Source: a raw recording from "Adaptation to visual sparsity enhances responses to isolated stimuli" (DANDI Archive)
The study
The authors image genetically targeted optic-lobe neurons of living, head-fixed flies by two-photon microscopy while the fly views light and dark patterns. They ask whether and how these cells adapt to stimulus sparsity, that is, whether contrast changes are rare and isolated or dense.

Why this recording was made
It is one of many, from several cell types and flies. Here Mi1 neurons, medulla cells of the ON (brightening) pathway, express GCaMP6f (brighter = more calcium) and the light-gated activator Chrimson (driver R19F01), in a female 2-7 days old. One optical plane, 930 nm excitation. Top: fluorescence, background-subtracted. Bottom: difference from each pixel's median in this clip (grey none, white brighter, black dimmer). The clip is about one minute (0-59.29 s, 168 frames) starting 6.3 min into a 10 min recording; three raw frames are averaged per frame, about 0.36 s each, so faster changes are blurred. Times are approximate, because the frame rate was inferred. Scale, stimuli, any activating light and their times are not recorded. Speckle is photon noise; paired black and white edges may be tissue motion; faint stripes may be stray stimulus light. The clip was not chosen for its content and may be uneventful.

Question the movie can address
Does Mi1 calcium change during this minute and, if so, where, when and in which direction?

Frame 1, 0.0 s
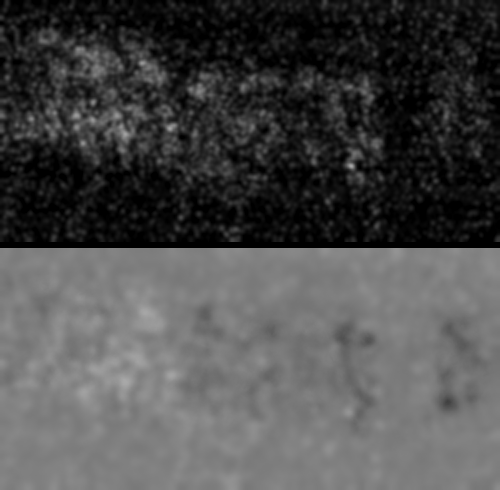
Mi1 neurons carry brightening signals through the medulla, roughly one cell per column, each column viewing one point in space. In other work, light increments reduce glutamate release from lamina neuron L1 and so relieve inhibition of Mi1 through the chloride channel GluClα, with GABAergic inhibition sharing the task [PMC6845231]. Mi1 depolarises, calcium enters, and its cholinergic terminals in the deep medulla excite T4 motion detectors. GCaMP6f reports that calcium here. Chrimson could drive its host neurons directly, but whether any activating light or pattern is on is unknown. The study asks whether such cells adjust their responses when contrast changes are sparse or dense; this minute can show only where and when calcium moves.

Mi1 arbors now glow weakly in two broken bands joined by faint neurites, possibly layers M1 and M5, though the plane does not identify them. Calcium is uneven between columns: the arbors in the brighter cluster at one end of the row sit slightly above their clip median, while at least two columns toward the other end sit below theirs, as dark swellings, in one column linked by a thin process. That neurite-shaped deficit suggests lower calcium in particular cells, but a small bright spot beside one dark neurite leaves room for slight tissue displacement. One frame cannot separate a response from ongoing fluctuation.

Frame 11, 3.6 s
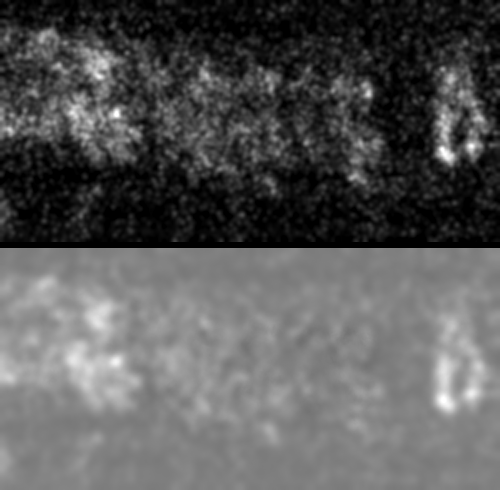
Mi1 calcium rises first in single columns and then across the whole row. The cluster's inner edge brightens at about 0.4 s. A mid-row column follows at 0.7 s, reaching about twice its median in both arbor bands together, fades over the next second and partly recovers at 2.1-2.5 s. The isolated column at the far end, at roughly half its median at first, passes it at 2.1 s. By 3.6 s every column is above its median: the mid-row cells and the end column's inner neighbour modestly, the cluster by up to twofold or more, and the end column strongest, outlining two parallel neurites with bright swellings at their deeper tips.

Whole arbors brightening in place fit depolarisation of cells better than tissue displacement, and make the end column's earlier deficit probably real low calcium. Local brightening at each column's point in space could produce the separate early rises, as could spontaneous activity. The joint rise at 3.6 s suggests that input shared by many columns is now acting as well, such as a wider brightening or Chrimson drive. The end column's climb over a second or more outlasts GCaMP6f's own rise, suggesting sustained or repeated input.

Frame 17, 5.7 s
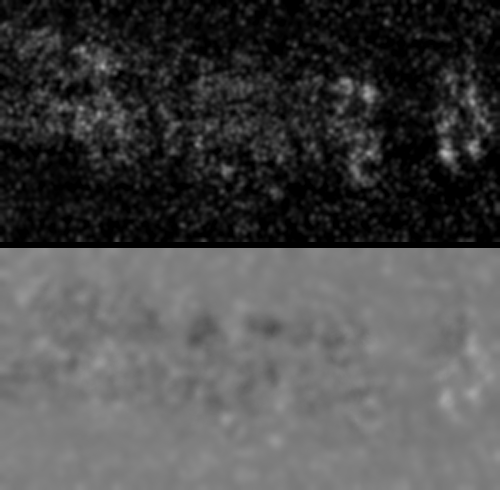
Mi1 calcium is raised along almost the whole row from 3.6 s to about 5 s, then falls nearly everywhere within one frame. The maxima almost coincide: the cluster's main column peaks at 4.3 s through both arbor bands and a faint process beyond them, probably its own axon; the end column peaks at 4.3-4.6 s, at about three times its median; mid-row cells and the end column's inner neighbour peak at 4.6 s. The columns differ more in how long they hold their excess. Mid-row is back near its median by 5.3 s, when the cluster's outer edge and the inner neighbour are still well above theirs.

Between 5.3 and 5.7 s all but the end column drop below median, most clearly the mid-row arbors of the outer band. The end column's tips stay slightly raised. GCaMP6f can decay quickly enough to follow such a fall, so a shared loss of excitation, perhaps field-wide darkening restoring inhibition of Mi1, could explain it. A brief shift in focal plane could also dim every column together; whether the deficit persists will help separate them.

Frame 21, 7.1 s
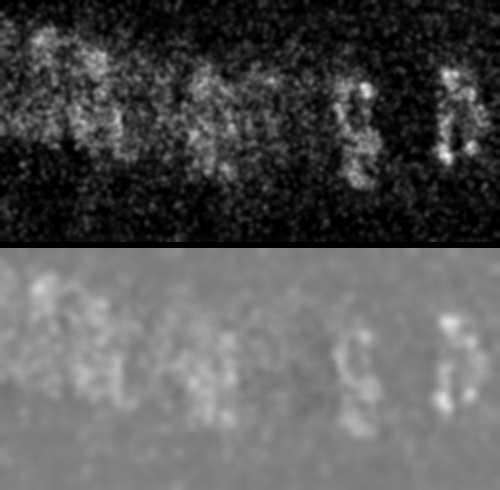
Mi1 calcium stays near or below median in most columns for roughly another 0.7 s, then the whole row rebounds together. At 6.4 s the outer band is below its median from mid-row to the end column's inner neighbour, and the end column's deeper tips have lost their excess, although the cluster's far edge has been creeping upward since 6.0 s. Between 6.4 and 7.1 s every column climbs. By 7.1 s the cluster, the mid-row column beside it, the inner neighbour and the end column stand at about one and a half to two times their medians in both bands, while the cells between inner neighbour and mid-row only regain roughly theirs, or stay slightly below.

The deficit's persistence and the differing recoveries above median weaken a brief focal shift, though slow drift could contribute. Broad brightening after darkening, relieving Mi1 of inhibition, would fit; so would Chrimson drive with uneven expression. The inner neighbour's deep arbor brightens one frame before its outer one, which could reflect compartment differences or slight refocusing.

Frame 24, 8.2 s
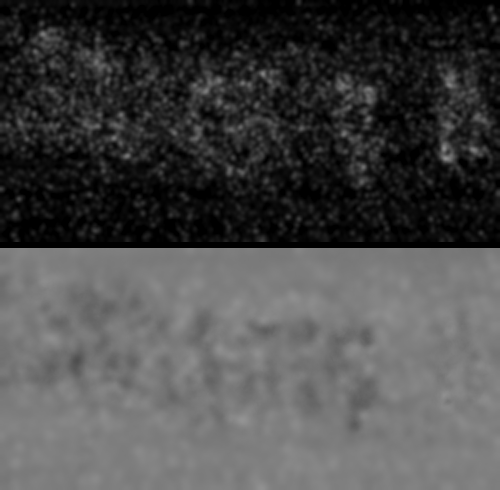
Mi1 calcium falls across the row for a second time, so the rebound at 7.1 s was a transient of about a second rather than a new sustained level. Every column starts to fall in the same frame interval, 7.1 to 7.5 s, but they lose different amounts. The cluster sheds nearly all its excess at once, while the end column's neurites and its inner neighbour keep about half. The inner neighbour is back at its median by 7.8 s, when the end column is still modestly raised and one outer arbor of the cluster slightly so. By 8.2 s the end column is at about its median and all the others are below theirs.

A common start with unequal declines suggests that one withdrawn input reaches many columns, which then differ in remaining drive or calcium clearance. The arbors hold their places and pattern while dimming, which favours falling calcium over a focal shift, though some motion blur is possible. Renewed darkening could restore inhibition of Mi1, or brief excitation could simply have ended. Two shared lows about 2 s apart hint at repeating input, but are too few to establish a rhythm.

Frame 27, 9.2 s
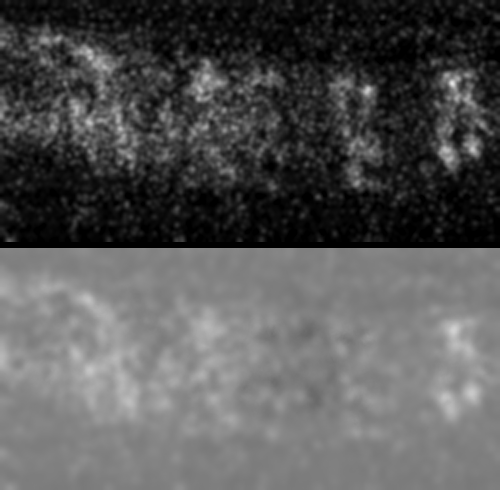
Mi1 calcium recovers from the second low within about a second, and the columns peak together at 9.2 s. The climb starts by 8.5 s in nearly all of them, with the end column and part of a mid-row column first above their medians; the mid-row column's outer arbor stands out by 8.9 s. By 9.2 s the cluster, the mid-row column beside it and the end column are at about one and a half to two times their medians, the end column from outer arbor to deep tips. The inner neighbour climbs only to slightly above its median. The cells between it and mid-row also step upward, but from so low a level that they remain below median.

The fast change is therefore shared, while each column rides on its own slower level. This peak follows the one at 7.1 s by about 2 s, which strengthens the hint of repeating input, though two cycles remain too few to call it a rhythm. A common input, such as wide brightening or Chrimson drive, could supply the shared step; local brightness history or ongoing activity could set the separate levels.

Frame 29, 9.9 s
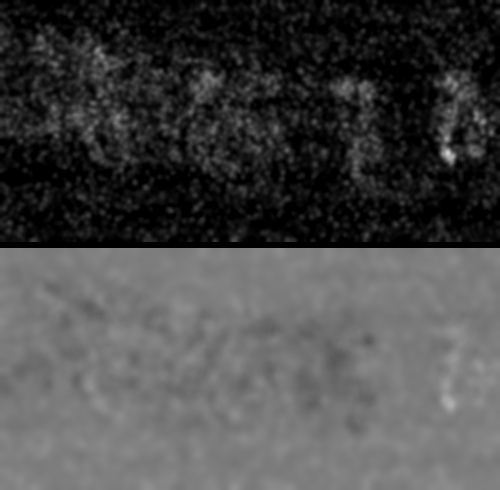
Mi1 calcium falls across the row for a third time, and again the cells let go together. Every column drops between 9.2 and 9.6 s, the cluster losing nearly all its excess in that step, and the decline continues to 9.9 s, when patches of both cluster bands, the mid-row column and the inner neighbour lie below median. Only the end column keeps some excess, mainly along one neurite and its deep tip, whereas the other neurite's tip was the brighter at 9.6 s. That switch could mean two cells or branches with separate drive, though slight movement could also cause it.

Lows now fall at about 6, 8.2 and 9.9 s, so alternating excitation and its withdrawal is more plausible, but not strictly periodic. A fall shared by the whole row within about 0.4 s points to a common cause, such as wide darkening or the end of Chrimson drive, rather than separate local events. Slight darkening between columns may reflect less out-of-focus fluorescence or stray light, so some of the fall may not be calcium.

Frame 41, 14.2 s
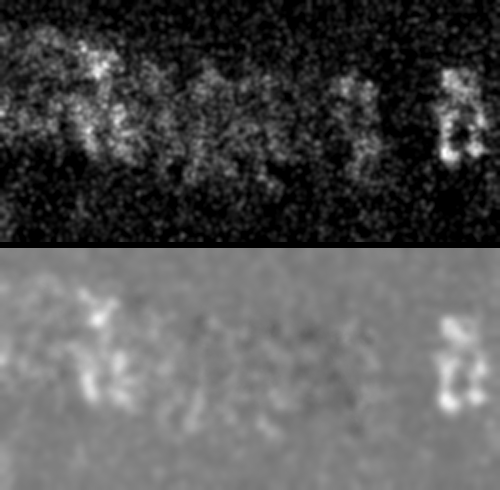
Mi1 calcium rebounds at 10.3 s, sags over about two seconds into its fourth and deepest low at 12.8 s, then climbs into a strong rise. The columns dip and recover largely together, but from different levels. From 10.3 to 12.4 s the end column stays clearly above its median while the inner neighbour and the cells beside it sit below theirs. At 12.8 s the end column falls to its median and every other column lies below its own, most deeply the inner neighbour and the cells next to it. The end column has nearly regained its excess by 13.1 s. At 14.2 s the whole row steps up: the cluster brightens through both bands and the neurite between them, the end column reaches about two and a half times its median along both neurites, and the inner neighbour, rising from well below, only reaches its median.

Shared fast changes riding on separate slow levels fit a common input added to local brightness history or ongoing activity; uniform Chrimson drive could supply only the first. The roughly 3 s gap since the previous low weakens a regular rhythm. Both end-column neurites now brighten together, so the 9.9 s switch gives little support for separate drive.

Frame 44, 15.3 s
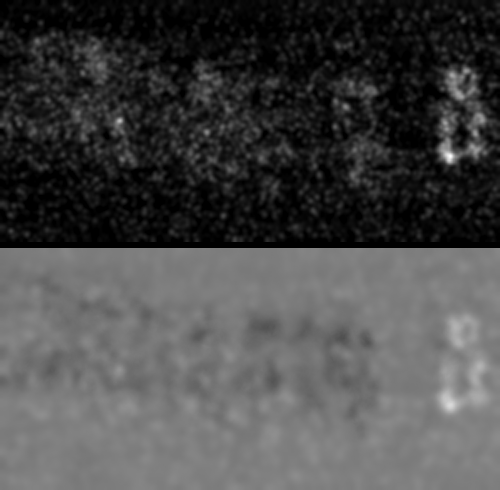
Mi1 calcium falls from its strong rise into a fifth shared low within about 0.7 s. The cluster is already past its maximum at 14.6 s, when the end column peaks along both neurites at roughly three times its median and several mid-row cells are slightly raised. From then on every column drops. By 14.9 s the cluster is nearly back to its median. By 15.3 s patches of its arbors, the mid-row outer band and both bands of the inner neighbour lie below theirs. The inner neighbour did take part in this rise, but from a level so low that it only touched its median before sinking again.

The end column fades too but keeps a clear excess, brightest at one deep tip, as it did at 9.9 s. Because its fast rises and falls track the rest of the row, its persistent excess probably reflects extra local excitation, although slower calcium clearance is possible. Withdrawal of a wide brightening, with inhibition of Mi1 returning, could explain the shared fall, as could the end of Chrimson drive. A faint horizontal step in background at 15.3 s could be stray light changing mid-scan, so the shallowest deficits may not be calcium.

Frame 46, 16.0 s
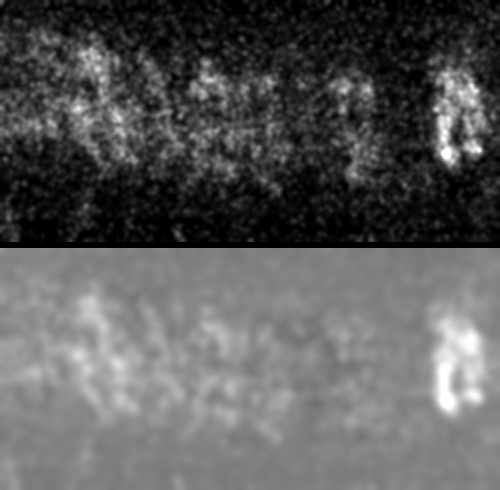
Mi1 calcium rebounds from the fifth low almost at once, and the whole row rises together in two successive frames. By 15.6 s both bands of the cluster are above median and the mid-row column beside it slightly so, while mid-row outer arbors and the inner neighbour are still partly below theirs but climbing. By 16.0 s mid-row cells have risen in both bands, and the inner neighbour is slightly above its median. The end column, which had never lost its excess, climbs to more than three times its median along both neurites, its outer arbor and its deep tips, so new calcium probably adds to what had not yet cleared.

Faint processes below the cluster also appear, perhaps Mi1 axons heading for deeper layers. They fit calcium spreading through whole cells, but the end column's broader outline suggests that slight movement or refocusing contributes. Renewed wide brightening that relieves inhibition of Mi1 could explain the shared rise; Chrimson drive remains possible. The columns differ in size and starting level rather than timing, which again suggests one common input acting on cells in different states.

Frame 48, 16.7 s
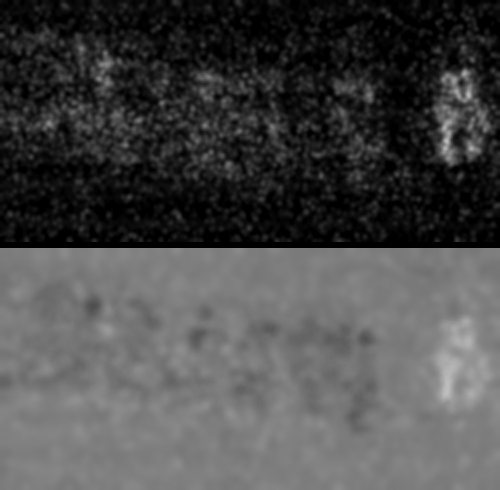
Mi1 calcium falls into a sixth shared low, about 1.4 s after the fifth. The cluster has already lost some of its excess by 16.3 s, when mid-row cells are still modestly raised and the inner neighbour is back near its median, while the end column remains near its peak. Between 16.3 and 16.7 s every column drops, and by 16.7 s all but the end column are below median, the inner neighbour in both bands and several outer arbors most clearly.

The end column falls in the same step as the rest, losing about two thirds of its excess within one frame, yet it started so high that it still stands well above its median. That rapid fall weakens slow calcium clearance as the reason for its persistent excess; stronger or longer local excitation fits better. A wide darkening that restores inhibition of Mi1, or the end of Chrimson drive, could end the rise. In the cluster, a dark spot beside a bright one in the outer arbor suggests slight tissue movement, so the compact outer-band deficits may not all be calcium.

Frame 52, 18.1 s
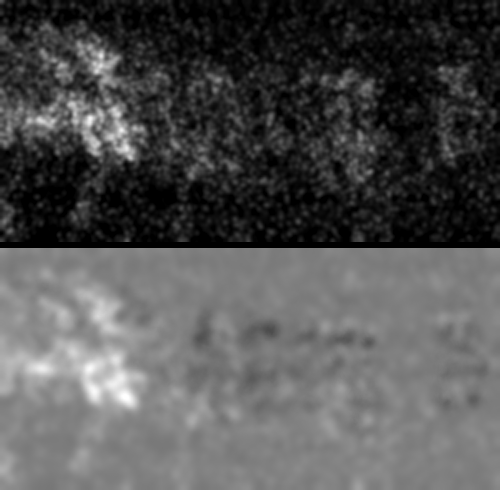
Mi1 columns part company: calcium surges in the cluster while it drains from the end column, the first clear break in the row's shared rises and falls. At 17.0 s the row apart from the end column is at its lowest so far, and it recovers only weakly by 17.4 s. The cluster's deep arbors edge above median by 17.8 s, with outer ones still low, and then both bands jump within one frame, the deep band to more than twice its median, along with a faint process below them that is probably an axon. This fits abrupt depolarisation of whole cells.

The end column stays well above median at 17.0 s and holds some excess in its deep tips through 17.4 s, reaching its median at 17.8 s and dipping below by 18.1 s. Opposite movements disfavour uniform Chrimson drive, and fit local brightening or ongoing activity. The end column's outline also shifts slightly and softens at 18.1 s, so a small movement or refocusing may add to its loss. The inner neighbour's deep arbor recovers to about median, but compact outer-band deficits persist there and mid-row, from low calcium or slight displacement.

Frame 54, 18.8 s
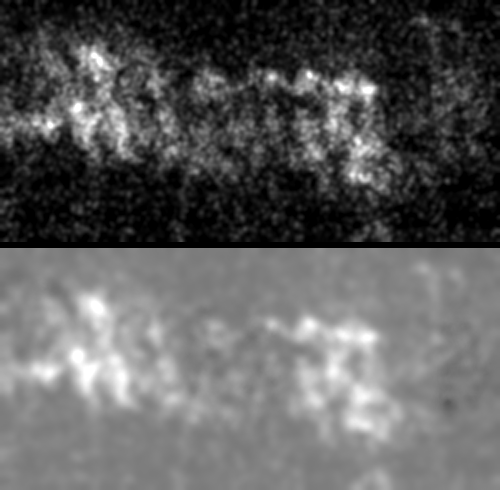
Mi1 calcium now climbs steeply in the end column's inner neighbour, reversing the usual order in which the end column is strongly raised and this cell stays low. At 18.5 s the cluster reaches its peak in both bands, and the inner neighbour and the cells beside it are already well above their medians while mid-row arbors are still below. By 18.8 s the inner neighbour is at more than two and a half times its median in both bands and the neurites between them, with a faint process below that is probably its axon. Mid-row arbors also rise above median, and the end column stays near median, one deep tip slightly below.

Because mid-row lags the cells on either side, a simple sweep along the row fits poorly; separate local brightening or ongoing activity fits better. Several compact outer-band deficits from 18.1 s become bright at much the same places, making them more probably real low calcium than displacement. Crisper arbors here, a softened end column and a faint structure newly visible outside its outer arbor suggest some refocusing, so the end column's apparent silence is less certain than its neighbour's surge.

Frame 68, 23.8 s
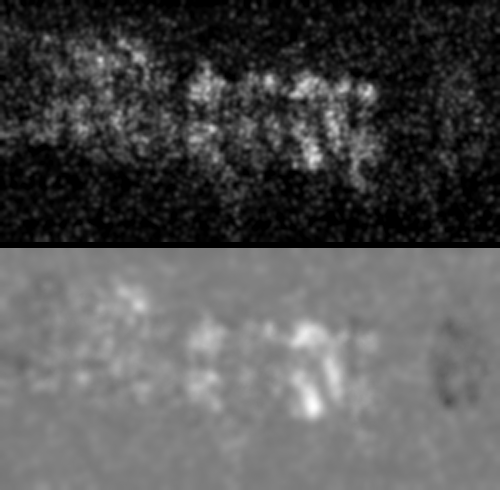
Mi1 calcium now stays raised across most of the row for about four and a half seconds, the longest shared elevation so far, with the end column excluded. Mid-row cells join in both bands by 19.2 s, and until 23.1 s nearly everything from the cluster to the inner neighbour stays around twice its median or more. The cluster's far edge declines first; its main columns wane gradually, the inner neighbour is strongest around 21.3-22.0 s and the mid-row column beside the cluster at 23.1 s. Between 23.1 and 23.8 s the cluster loses most of its excess.

Two slanting neurites and one deep tip in the inner neighbour stay bright as its arbors beside the end column fade, so what I called one column probably contains several cells. The end column hovers near its median until about 22.4 s and then sinks below, reversing its earlier prominence; its softened outline leaves room for a small focal shift.

A steady brightening could sustain this: in other work Mi1's response to a 5 s flash peaks, then settles within 2 s to a plateau [PMC6845231]. Repeated local brightening or prolonged Chrimson drive sparing the end column also fits. Focal drift explains the cluster's quick fall poorly.

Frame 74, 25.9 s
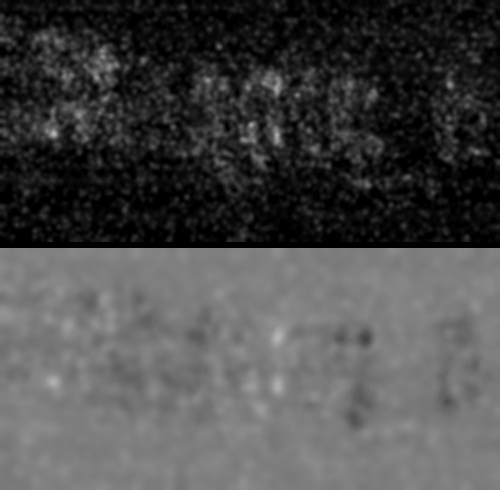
Mi1 calcium drains from the row over about a second, ending the long shared elevation. The inner neighbour's slanting neurites and deep tip fade stepwise from 23.8 s and are only faintly raised by 24.9 s. The mid-row column beside the cluster holds its excess in both bands until 24.5 s, then falls to about median within one frame. The cells nearest the end column drop below median by 25.2 s and stay there, which supports several cells within the "inner neighbour". The end column remains low throughout, so this fall cannot be a simple exchange of activity between them.

Withdrawn brightening, with L1's inhibition returning, or the end of Chrimson drive could explain the decline. One mid-row cell rises against it, showing an outer arbor and neurite at 25.6 s and excess in both bands by 25.9 s, probably from local or spontaneous excitation. Mixed light and dark patches in the cluster, and a deep tip visible just beside its deficit at 25.9 s, suggest slight displacement, so the latest compact deficits may not all be calcium.

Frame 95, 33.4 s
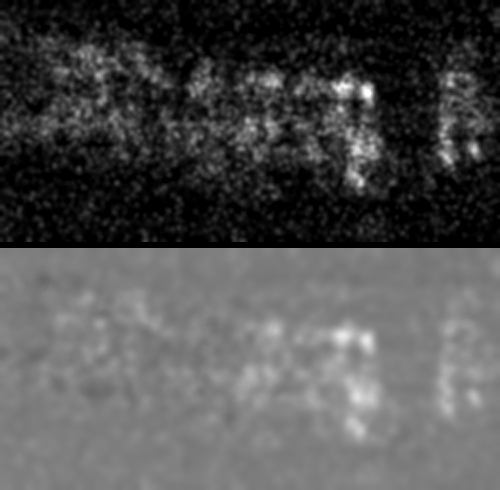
Mi1 calcium builds over several seconds in the inner neighbour's cells nearest the end column, and the end column finally joins them. Those cells, below median at 25.9 s, are slightly raised at 27.0 s, and their outer arbors flash briefly at 28.1 s. Around 28.4 s the cluster and mid-row sink. From 29.8 s the neighbour regains both bands and strengthens, with a dip near 33 s, to its present peak of about twice its median. The end column stays low through 30.9 s, rises briefly above median at 31.2-31.6 s, slips back by 32.3 s, and is now raised along both neurites and deep tips.

At 30.5 s a column at the cluster's inner edge lights from outer to deep arbor, with a faint process below, probably its axon. Its deep arbor fades by 31.6 s, but outer arbors there brighten again at 32.0-32.7 s, as a mid-row column joins. Such whole-cell excitation fits local brightening or ongoing activity.

Sites dark at 25.9 s are now among the brightest, so those deficits were probably largely low calcium, though sharper arbors suggest some refocusing. The end column's recovery argues against permanent focal drift. Local brightening or uneven Chrimson drive could produce the slow build-up.

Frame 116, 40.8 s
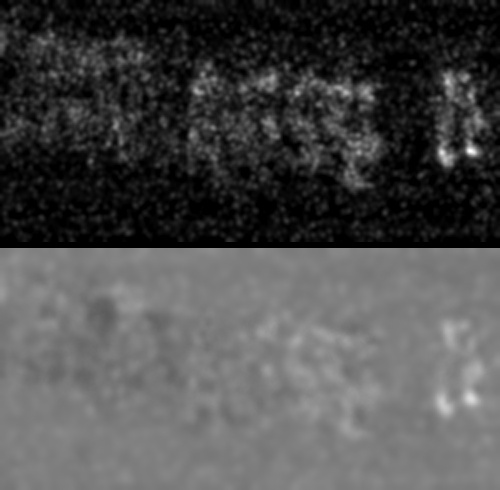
Mi1 calcium surges in the end column as its inner neighbour nears its peak, and the row then declines piecemeal. The end column more than triples its median between 33.4 and 34.1 s and holds that to 35.1 s, lit from outer arbor through both neurites to the deep tips. The inner neighbour peaks at 34.4 s, with mid-row raised and the cluster modestly so. The column beside the cluster peaks at 35.1 s, and the cluster's far edge lights in both bands at 36.2-36.6 s, just after the cluster dipped.

The inner neighbour loses half its excess by 35.5 s, but the end column holds on to 35.9 s before dropping steeply by 36.6 s. The inner neighbour then flares alone at 37.6 s, to about twice its median in both bands, and is back near median by 38.7 s. A weak elevation of mid-row at 38.3 s leaves one mid-row column and part of the cluster raised at 39.8 s. By 40.8 s the end column climbs again, strongest at both deep tips, while parts of the cluster dip.

The end column's strong return makes its long low probably withdrawn excitation rather than lost responsiveness. Overlapping local brightening or ongoing activity fits best; identical Chrimson drive explains the differing declines and solitary flare poorly.

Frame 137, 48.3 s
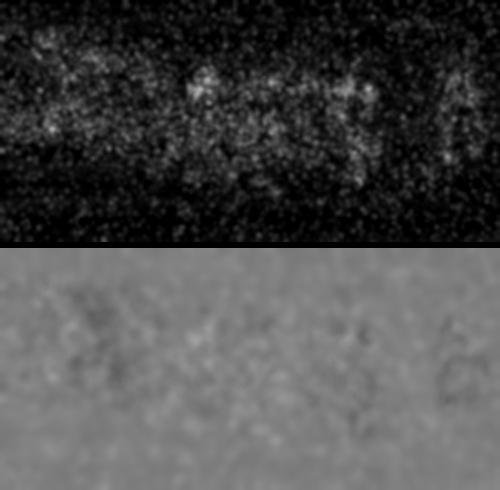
Mi1 calcium peaks in successive parts of the row, starting near the end column and finishing in the cluster, then settles close to median. The end column dips at 41.5 s and peaks at 42.2 s, lit from outer arbor to deep tips at about two and a half times its median, with its inner neighbour moderately raised in both bands. A mid-row column peaks at 43.0 s as they fade and still stands out at 43.3 s, its deep arbor ring-like. The column beside the cluster flashes in its outer arbor at 44.0 s. After a near-median lull at 44.7 s it lights strongly in both bands from 45.4 to 46.2 s while the cluster is low. By 46.9 s that column has largely fallen and the cluster is raised, its far edge until 47.6 s.

This order, spread over about five seconds, could reflect local brightening crossing the columns' points in space. However, the inner neighbour is raised again at 46.2-46.9 s and the column beside the cluster fires twice, so independent local brightening or spontaneous activity remains possible; uniform Chrimson drive fits poorly.

At 48.3 s the cluster is partly below median, consistent with lower calcium, but softened arbors and an outline-like deficit in the end column suggest some movement or refocusing.

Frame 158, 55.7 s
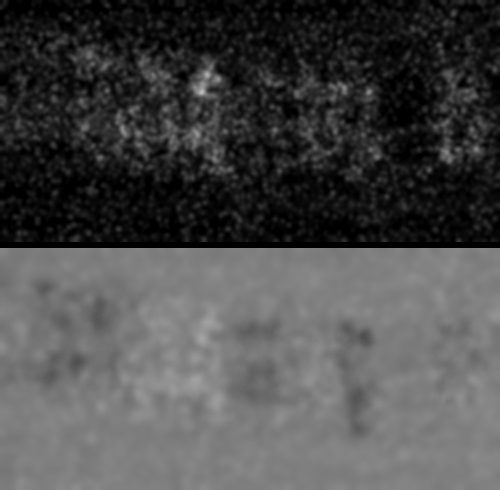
Mi1 calcium sinks into a prolonged low across the row, then returns cell by cell. From 49.0 to 52.5 s every column is below its median, many by about half. The end column and the neighbour cells beside it stay low through 54.7 s, so the end column's outline-like deficit at 48.3 s may have been the start of this fall rather than movement alone.

The cell at the neighbour's mid-row edge recovers as early as the cluster: it regains its median by about 52.9 s, and its outer arbor is up by half at 53.6 s. It is strongest at 54.3 s, lit from outer arbor to deep tip directly beside cells still dark. The cluster shows a faintly raised slanting neurite at 53.3 s and both bands at 54.0-54.3 s. By 55.7 s both have faded, the column beside the cluster is raised in both bands, and the end column nears median.

Withdrawn excitation followed by local brightening or ongoing activity fits. Simultaneous recovery in separated cells argues against one sweep. Softened arbors, and a structure above the end column that shows only around 49-51 s, suggest refocusing deepened the low early on, but it cannot explain adjacent opposites.

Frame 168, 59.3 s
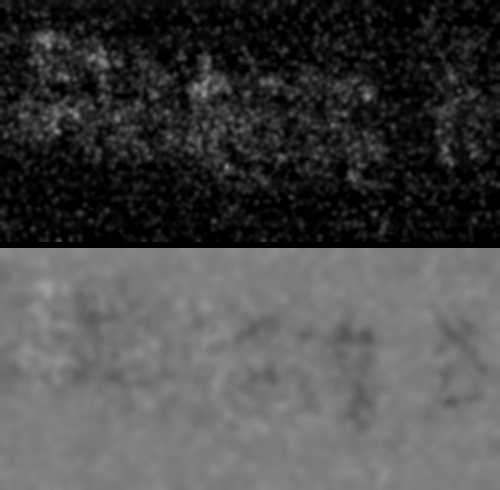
Mi1 calcium falls almost everywhere, then returns clearly in just two places. The column beside the cluster loses its excess between 55.7 and 56.4 s, and by 56.8 s the whole row is below median. By 57.5 s the column at the cluster's outer edge has risen in both bands, as has the cell at the inner neighbour's mid-row edge. That cell is back near median by 58.2 s, while the cluster-edge column, at about twice its median in the outer band, holds until 58.9 s and then fades within one frame. Local brightening or spontaneous excitation of whole cells fits this better than uniform Chrimson drive.

The neighbour cells nearest the end column have been low in every frame since 49.0 s, probably from withdrawn excitation. The end column approached median only briefly, though its thin, oblique deficits at 59.3 s may include slight displacement.

Mi1 calcium therefore rose and fell repeatedly this minute: largely in unison along the row for the first 18 s, then mostly column by column, apart from one long shared elevation and one long shared low. Without stimulus times, the cause remains open.

